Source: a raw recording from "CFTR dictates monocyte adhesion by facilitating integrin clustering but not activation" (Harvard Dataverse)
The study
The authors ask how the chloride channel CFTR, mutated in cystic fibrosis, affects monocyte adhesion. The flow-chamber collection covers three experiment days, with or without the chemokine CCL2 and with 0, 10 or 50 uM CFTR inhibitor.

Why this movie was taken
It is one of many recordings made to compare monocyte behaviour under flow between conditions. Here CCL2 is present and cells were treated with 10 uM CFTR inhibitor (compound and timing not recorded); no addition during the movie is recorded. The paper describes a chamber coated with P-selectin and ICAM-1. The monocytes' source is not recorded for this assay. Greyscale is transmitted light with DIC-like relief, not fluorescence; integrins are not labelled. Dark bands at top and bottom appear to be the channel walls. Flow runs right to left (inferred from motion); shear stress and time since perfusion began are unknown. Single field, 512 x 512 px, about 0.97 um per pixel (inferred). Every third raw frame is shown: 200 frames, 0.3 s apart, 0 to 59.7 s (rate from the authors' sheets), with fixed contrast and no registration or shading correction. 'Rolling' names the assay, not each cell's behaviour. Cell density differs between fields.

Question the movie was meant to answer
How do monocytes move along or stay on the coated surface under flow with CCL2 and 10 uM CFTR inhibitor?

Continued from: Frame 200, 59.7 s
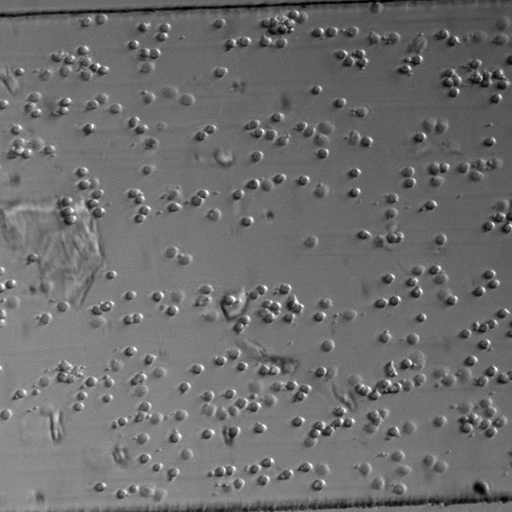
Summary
In this chamber, P-selectin presumably lets monocytes tether and roll through PSGL-1, while activated β2 integrins can hold them on ICAM-1. From 0 to 59.7 s, roughly three-quarters of the cells present at the start keep their places, probably through such firm adhesion, though integrin state is unseen and the pale ones could be sticky, unhealthy cells. Lone rollers typically move at 1–6 µm/s. One midfield roller covers about 200 µm in the minute without arresting.

Grouped cells behave differently. They gather over held neighbours, pause, then skip 20–55 µm in under a second, as at 20.1–20.4, 39.0–39.6 and 43.2–43.8 s, while most held cells stay.

A minority of arrivals stay for good. Near the upper wall, one held cell gains two neighbours by about 15 s and a third by 27.0 s, and all four keep their places to 59.7 s. Beside the midfield debris, two held cells each gain a neighbour that likewise remains. A lone midfield roller stops near 40 s on open coating and another by about 45 s. Capture is therefore mostly transient but sometimes lasting.

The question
The movie answers partly. With CCL2 and 10 µM inhibitor, monocytes show held, rolling and pause-and-skip behaviours together. Frames at 0.0 and 59.7 s show the persistent held population; 20.4, 31.2, 46.5 and 59.7 s show both lasting newcomers and continued rolling. The interval 43.2–43.8 s shows a joint release best.

Lasting holds fit integrin arrest, but long selectin holds, neighbour contacts or nonspecific stickiness remain possible. Most held cells arrived before recording. One field from the same day without CCL2 or inhibitor looks very different: nearly all its cells roll, and only about one starting position in seven still looks the same after a minute. That suggests the holding here depends on CCL2. A second 10 µM field and a CCL2 field with 50 µM inhibitor each keep about 60%, so fields of one condition vary as much as doses do. Without CCL2 fields lacking inhibitor, at known shear and density, the comparison cannot say whether CFTR inhibition changes adhesion.

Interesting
1. Touching monocytes often release together and travel far faster than lone rollers. Stacking may replace surface bonds with cell–cell bonds and increase drag. I am fairly sure of the pattern, unsure of its cause. Tracking release against group size, diluting cells and blocking L-selectin or PSGL-1 between cells would test it.

2. Broad, pale cells mostly stay while others pass over them, yet at least one slipped (22.5 s). They could be spread, integrin-held cells or dying, sticky ones; they are few in the field without CCL2, which leans toward spreading. I am confident they form a distinct, mostly held class, not of its nature. Viability dye, focal series and β2-blocking antibody would separate these.

3. Some isolated rollers slow to a stop: one upstream of midfield shifts about 10 µm between 20.4 and 31.2 s, then only about 2 µm by 59.7 s, and the midfield cell that halts near 40 s had rolled about 90 µm. This could be gradual integrin engagement after enough contact with CCL2, or a local sticky spot. Confidence is moderate for the stops, low for the cause; continuous tracking with integrin-activation reporters, and coating without ICAM-1, would test it.

